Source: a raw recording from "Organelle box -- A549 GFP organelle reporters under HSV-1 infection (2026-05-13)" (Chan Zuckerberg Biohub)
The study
Live A549 human lung adenocarcinoma cells, each well carrying one of eight GFP-tagged organelle markers, were filmed either uninfected or with mCherry-tagged herpes simplex virus 1 (HSV-1) added at MOI 3. This collection uses RAB11A: 16 fields of one virus-treated well (C5) and 9 of one uninfected well (D5). Fields of one well may overlap and are not independent replicates.

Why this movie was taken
It is one field of virus-treated well C5, recorded as part of a systematic set and not chosen for what it shows. Top left: GFP-RAB11A, marking recycling endosomes, as a maximum projection that may not span the cells' whole depth. Top right: label-free phase, one plane, reconstructed from brightfield. Bottom left: the virus's mCherry, which fills infected cells, one plane. Bottom right: Hoechst (DNA), one plane. Spinning-disk confocal, 0.352 µm per pixel; 8 frames at 0, 3, 6, 9, 12, 15, 18 and 21 h after virus addition. Cells can move, divide or detach unseen between frames. Fluorescence is shown at fixed contrast with gamma 0.7, and the brightest parts can saturate; bleaching, drift and focus are not corrected.

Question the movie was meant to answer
Do the RAB11A signal, cell shape, nuclear DNA stain and viral mCherry change over 21 h after virus addition, and if so when and in which cells?

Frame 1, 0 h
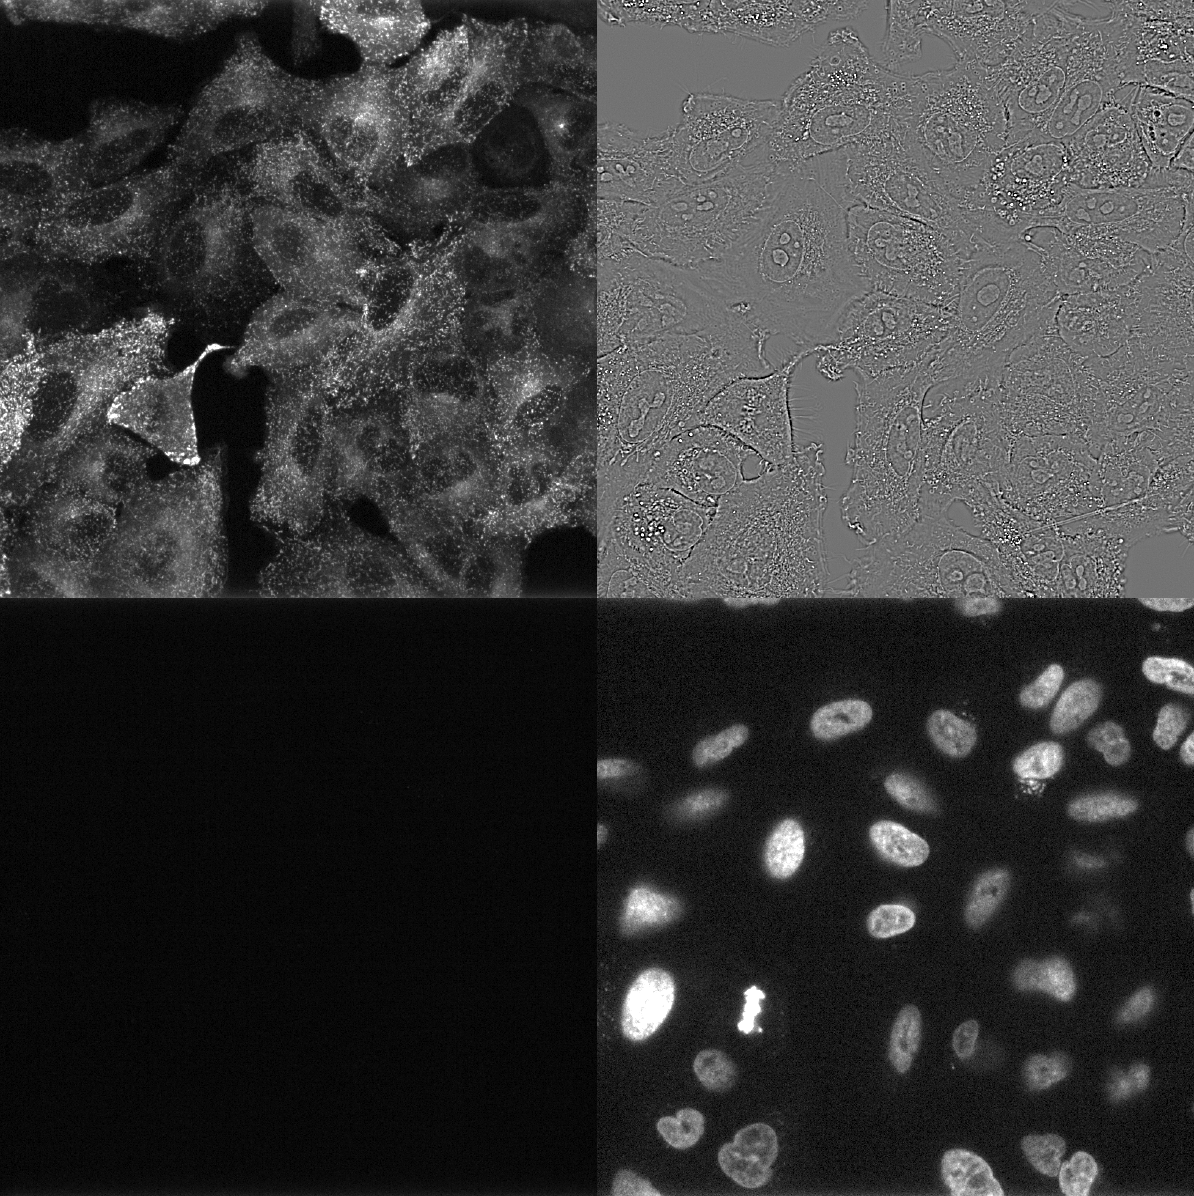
These A549 cells form a nearly confluent, spread epithelial sheet in which RAB11A, a small GTPase, sends recycling endosomes and their cargo back to the plasma membrane along microtubules and actin. GFP-RAB11A marks this as scattered cytoplasmic puncta over a diffuse pool, with brighter perinuclear patches in some cells, probably the pericentrosomal recycling compartment. Marker level already differs between neighbours, so each cell is best compared with itself.

HSV-1 delivers its genome to the nucleus, where it is transcribed, replicated and packaged; in other work, enveloping capsids draw on Golgi-derived and endocytic membranes, and Rab11 has been implicated in that traffic. The experiment asks whether infection rearranges this compartment, the nucleus and cell shape.

At 0 h the sheet shows no sign of infection. No cell has detectable viral mCherry, as expected before viral gene expression; this does not tell us which cells have taken up virus. Interphase nuclei are mostly smooth ovals, some lobed, with textured chromatin and distinct nucleoli in phase. The population is cycling: one cell has aligned its condensed chromosomes in a metaphase plate. It has pulled in its margin, leaving fine retraction fibres, and RAB11A is bright along its edge, partly perhaps because the cell is thicker there.

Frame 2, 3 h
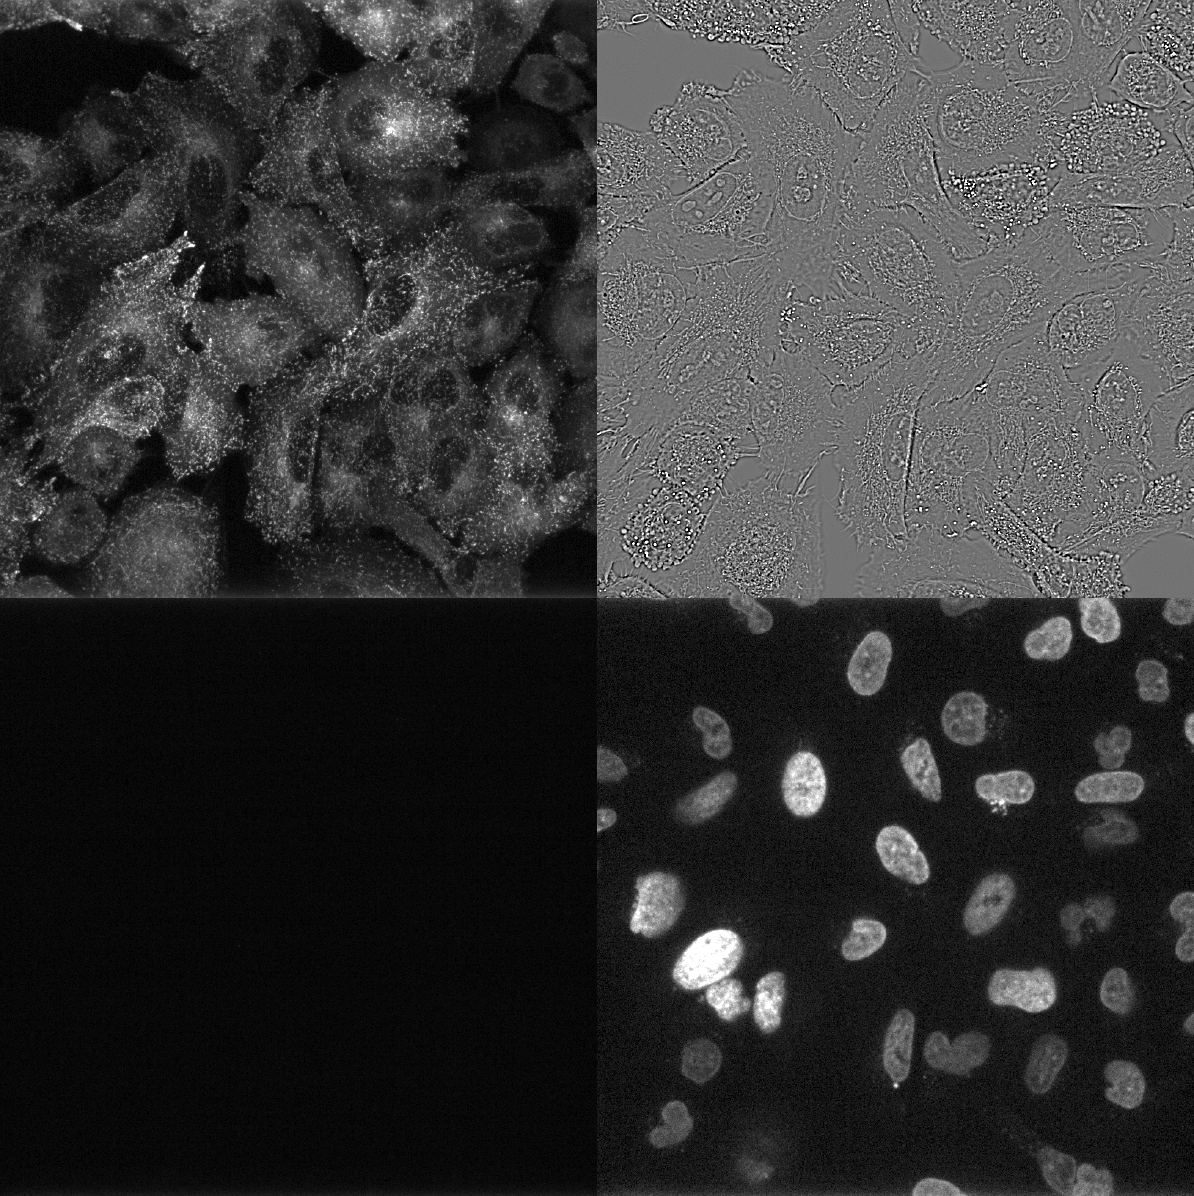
The metaphase cell has very probably divided: its plate is gone, and two small nuclei with bright, coarse chromatin lie side by side there, one irregularly lobed. The probable daughters have re-spread, and scattered RAB11A puncta replace the bright mitotic edge, as expected when recycling endosomes redistribute after cytokinesis. The division itself fell between frames. Neighbours have moved into much of the adjacent gap, so the sheet remains motile.

RAB11A endosomes have gathered more strongly beside the nucleus in one upper cell, and the nucleus is indented on that side. This is probably the pericentrosomal recycling compartment, where centrosome and microtubules can dent the nucleus. Several other nuclei are kidney-shaped or lobed, but some were already lobed at 0 h and focus differs, so neither change can be assigned to infection.

No cell has detectable viral mCherry. In other work, HSV-1 gene expression begins within the first few hours, so early infection could precede detectable reporter.

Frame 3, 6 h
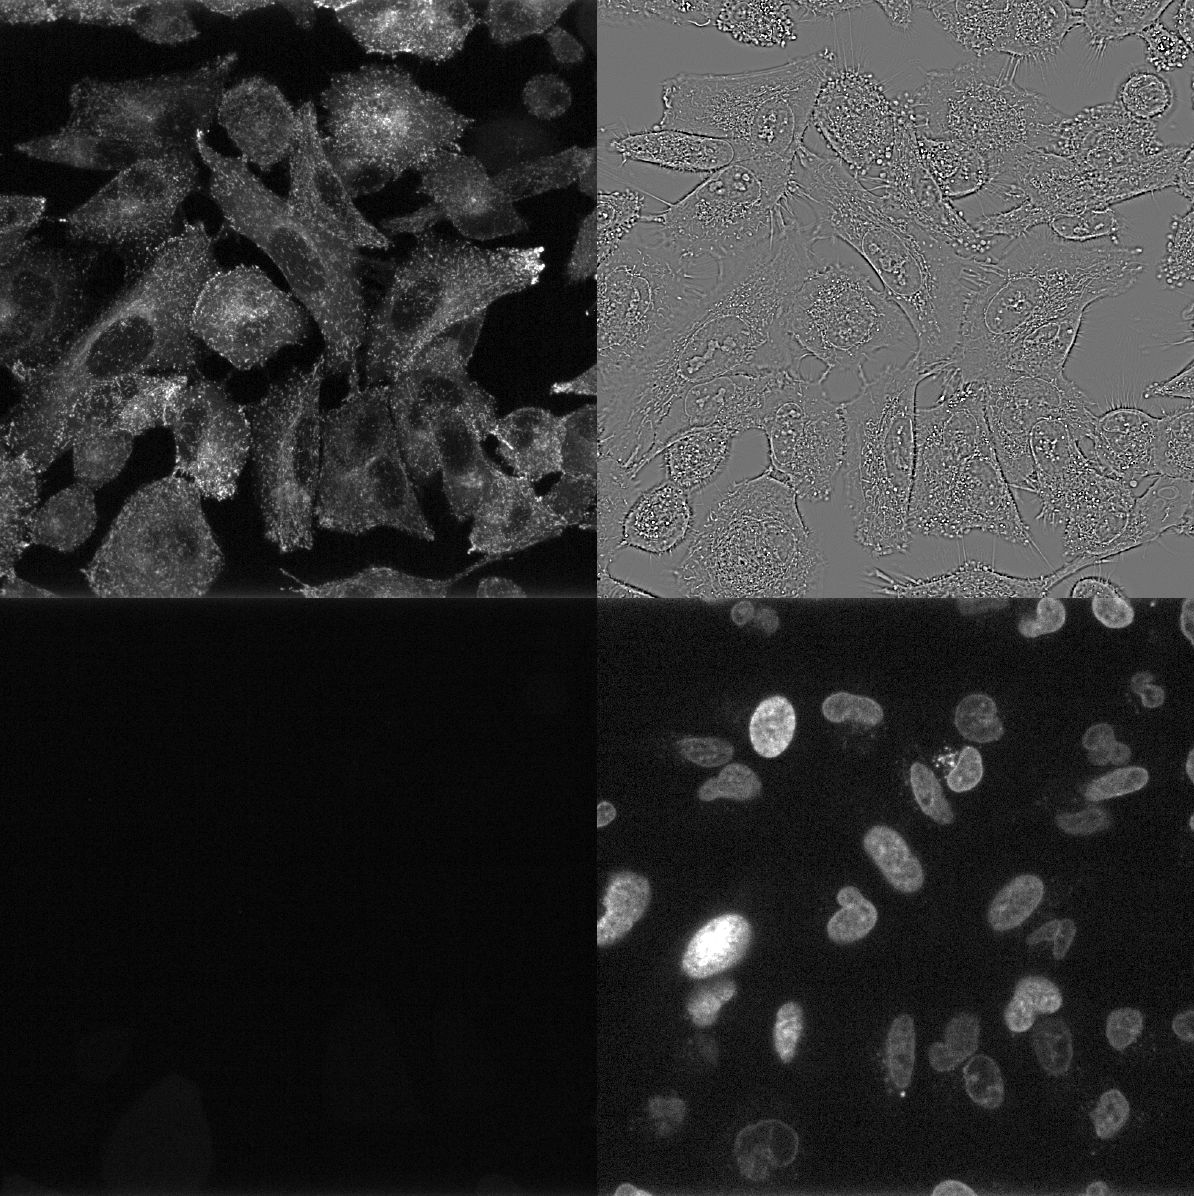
The sheet is pulling apart: cells across the field retract into narrower, angular or rounded shapes, opening gaps spanned by retraction fibres that mark former adhesions, and the area they cover falls from about 93% to 78%. Cells in the uninfected well do the opposite over the same hours, spreading and closing their gaps, so general culture or imaging stress is an unlikely cause. Early effects of virus exposure are the probable one, since HSV-1 is known to weaken junctions and remodel actin, although only one well of each kind was filmed and most retracting cells have no detectable reporter.

Viral mCherry is now barely detectable in a few cells, most clearly the large, broad cell at the lower left, showing that viral gene expression has reached visible levels there first. Its nucleus has a thin DNA-bright rim around a dim interior, as does a nucleus in or beside another faintly positive cell. Chromatin pushed aside by viral replication compartments would look like this, but the lower-left nucleus was out of focus at 3 h.

RAB11A endosomes remain punctate but gather at some retracted edges and one protrusion tip, while the upper cell's perinuclear cluster is less compact. Cell thickening may contribute to the edge signal.

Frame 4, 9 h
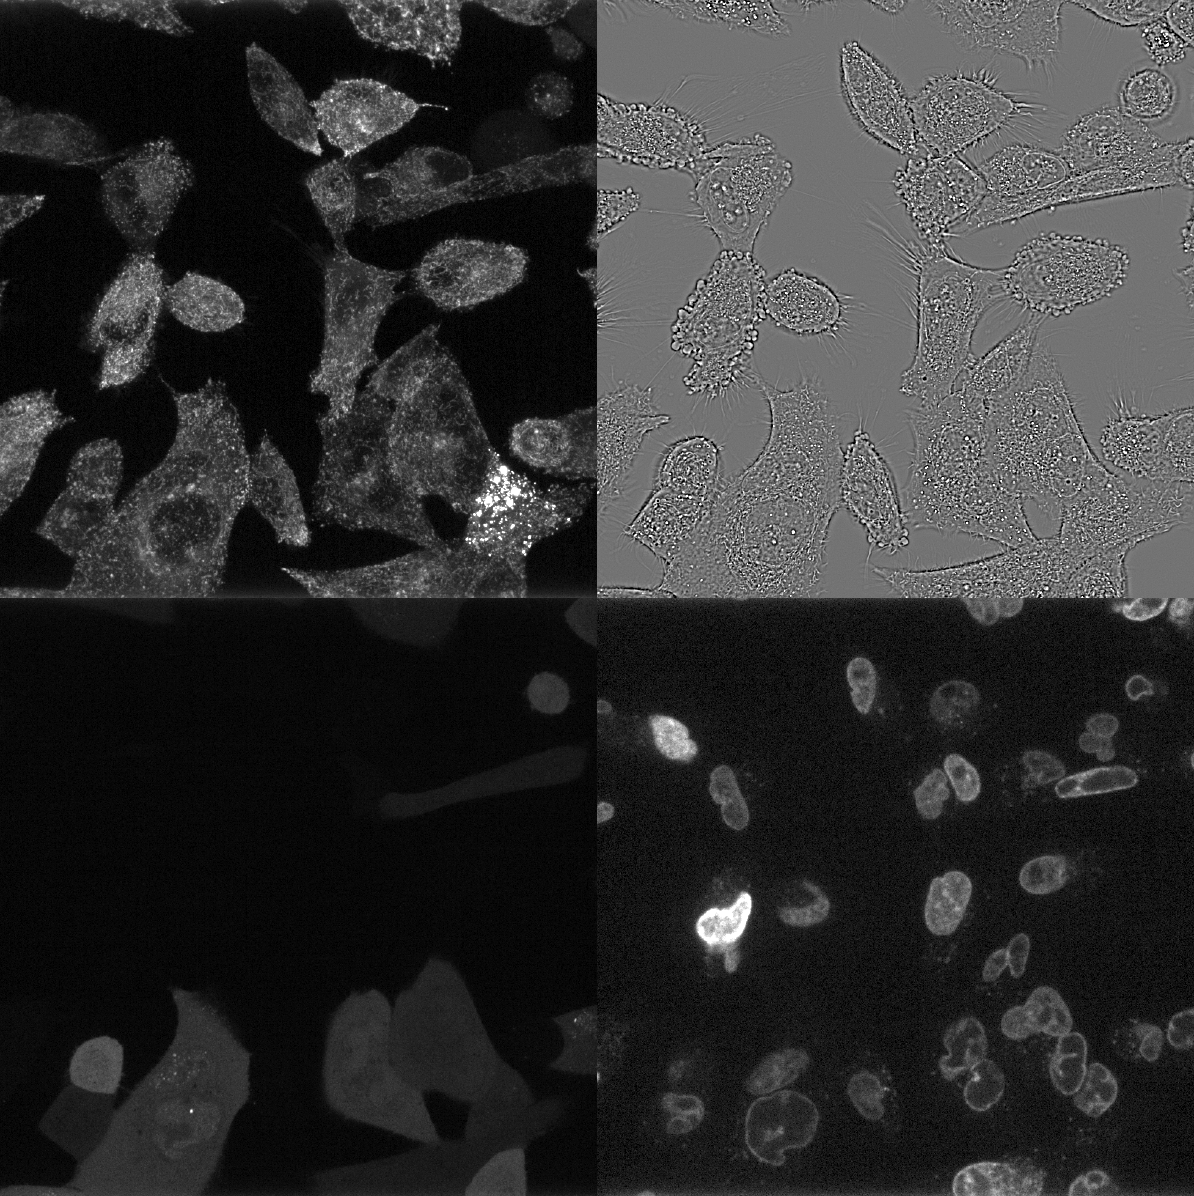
Infection now diverges across the field. Viral mCherry is clear in a subset, including the large lower-left cell, its small rounded neighbour, adjoining lower cells, a rounded upper-right cell and a long one below it, so viral gene expression has risen there. Several positive nuclei have a thin Hoechst rim around a dim interior; the lower-left one is now large and in focus, with patchy mCherry inside. This strengthens the case for replication compartments displacing chromatin. A second nucleus now shares that cell's evenly mCherry-filled cytoplasm, where at 6 h only one was seen; cell fusion or an overlapping neighbour could explain it.

Retraction deepens, and cells now cover only about 56% of the field. Most broad positive cells stay spread, whereas many cells without detectable mCherry have shrunk, become knobbly and lost neighbours' contact. One contains a smaller, irregular, very bright nucleus, suggesting condensation and stress. Retraction does not track reporter level, but uninfected cells keep spreading over these hours, so virus exposure remains the likelier trigger, acting before or without visible reporter.

RAB11A forms large bright bodies in one faintly positive lower-right cell, perhaps swollen or clustered endosomes, and collects around the lower-left nucleus. Other positive cells keep fine puncta or short tubules, so the bright bodies are not a general response yet.

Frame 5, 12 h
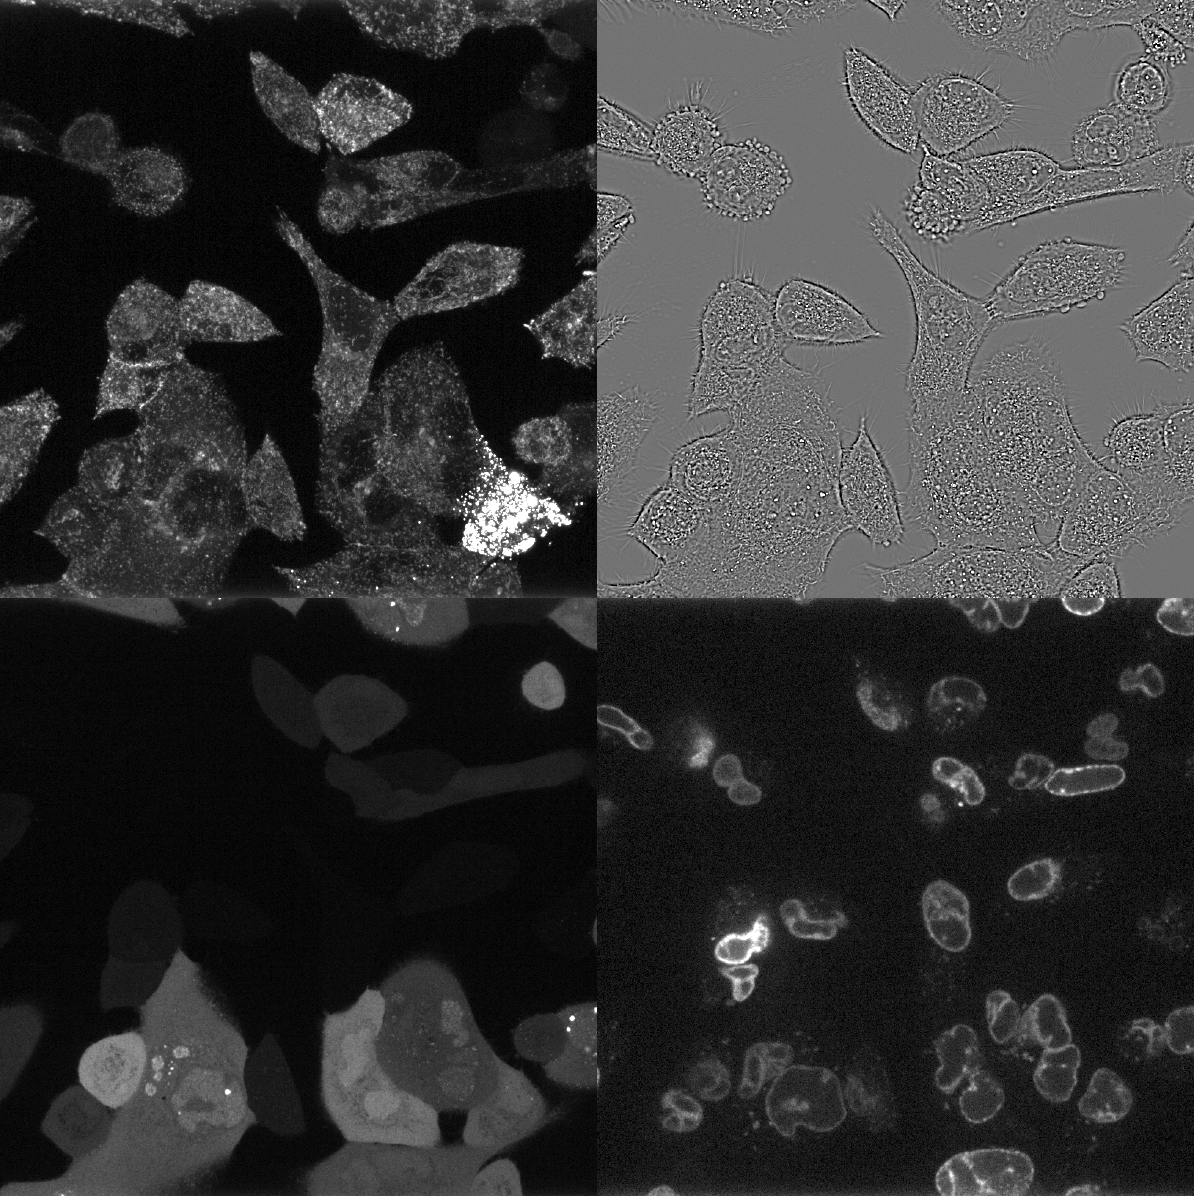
Viral gene expression is now spreading through the population as well as intensifying. mCherry has risen sharply in the large lower-left cell, its rounded neighbour and the lower cells, and has become detectable in the upper pair, faintly in retracted mid-left cells, and as a first trace in the central branched cell and its elongated neighbour. Hoechst rims around dim interiors now mark most nuclei, including the very bright mid-left one. That makes displacement of chromatin by replication compartments likelier there than the simple condensation and stress I suggested at 9 h, and suggests many reporter-negative cells were infected but lagging. Uninfected nuclei keep their even texture over the same hours.

In advanced cells, mCherry is concentrated in patches and discrete round bodies within nuclear areas, probably at replication compartments, though its fusion partner is unknown.

Retraction is partly reversible: several knobbly cells have smoothed or elongated, while the upper-left pair remains rounded and blebbed.

RAB11A bodies now crowd the lower-right cell, whose mCherry has also risen. Its RAB11A signal is at least 2.5 times what the whole cell held at 6 h, so gathering existing endosomes is not enough: marker must have accumulated, or come into the projected depth. Equally or more strongly positive neighbours retain mostly fine puncta, so so massive an accumulation looks cell-specific.

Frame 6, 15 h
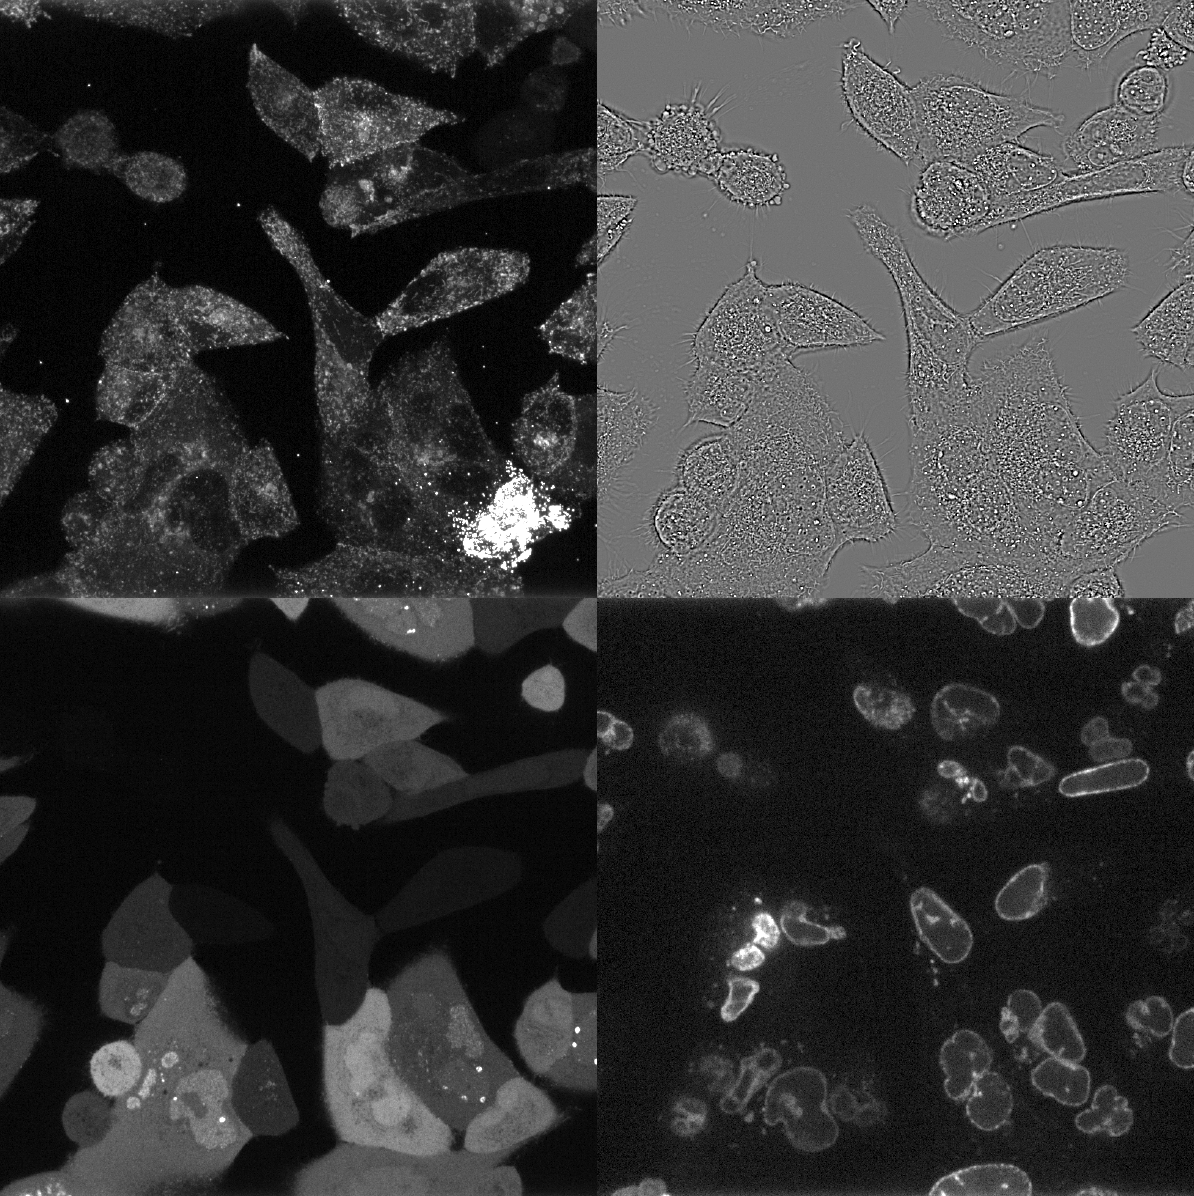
Viral gene expression reaches most of the field, with late cells catching up. mCherry rises steeply in the right-hand cell of the upper pair, in the retracted cell beneath it and in the mid-left cells. It also becomes clear in the central branched cell and, more weakly, its elongated neighbour. Their Hoechst rims and first trace of reporter both arose between 9 and 12 h, so chromatin displacement accompanied the onset of reporter rather than demonstrably preceding it. The rounded upper-left pair now shows only a trace of mCherry, consistent with delayed infection.

Several late-reporting cells spread again as mCherry rises, so the early retraction was not terminal collapse; changing viral control of adhesion, or recovery from an early response to virus, could account for it.

Nuclei are deforming further: the large lower-left one is more deeply indented with bigger mCherry patches, while the bright mid-left nucleus now appears as separate lobes, either lobulation or fragmentation in this single plane.

RAB11A bodies pack around the newly lobed nucleus of the lower-right cell, and rounder bright bodies appear in the middle upper cell. Elsewhere, modest juxtanuclear patches appear in several positive cells, perhaps recycling membranes regathering at the centrosome, while RAB11A fades along a mid-left contact. Small RAB11A-bright particles also begin to dot the cell-free gaps, probably membrane or debris shed by cells.

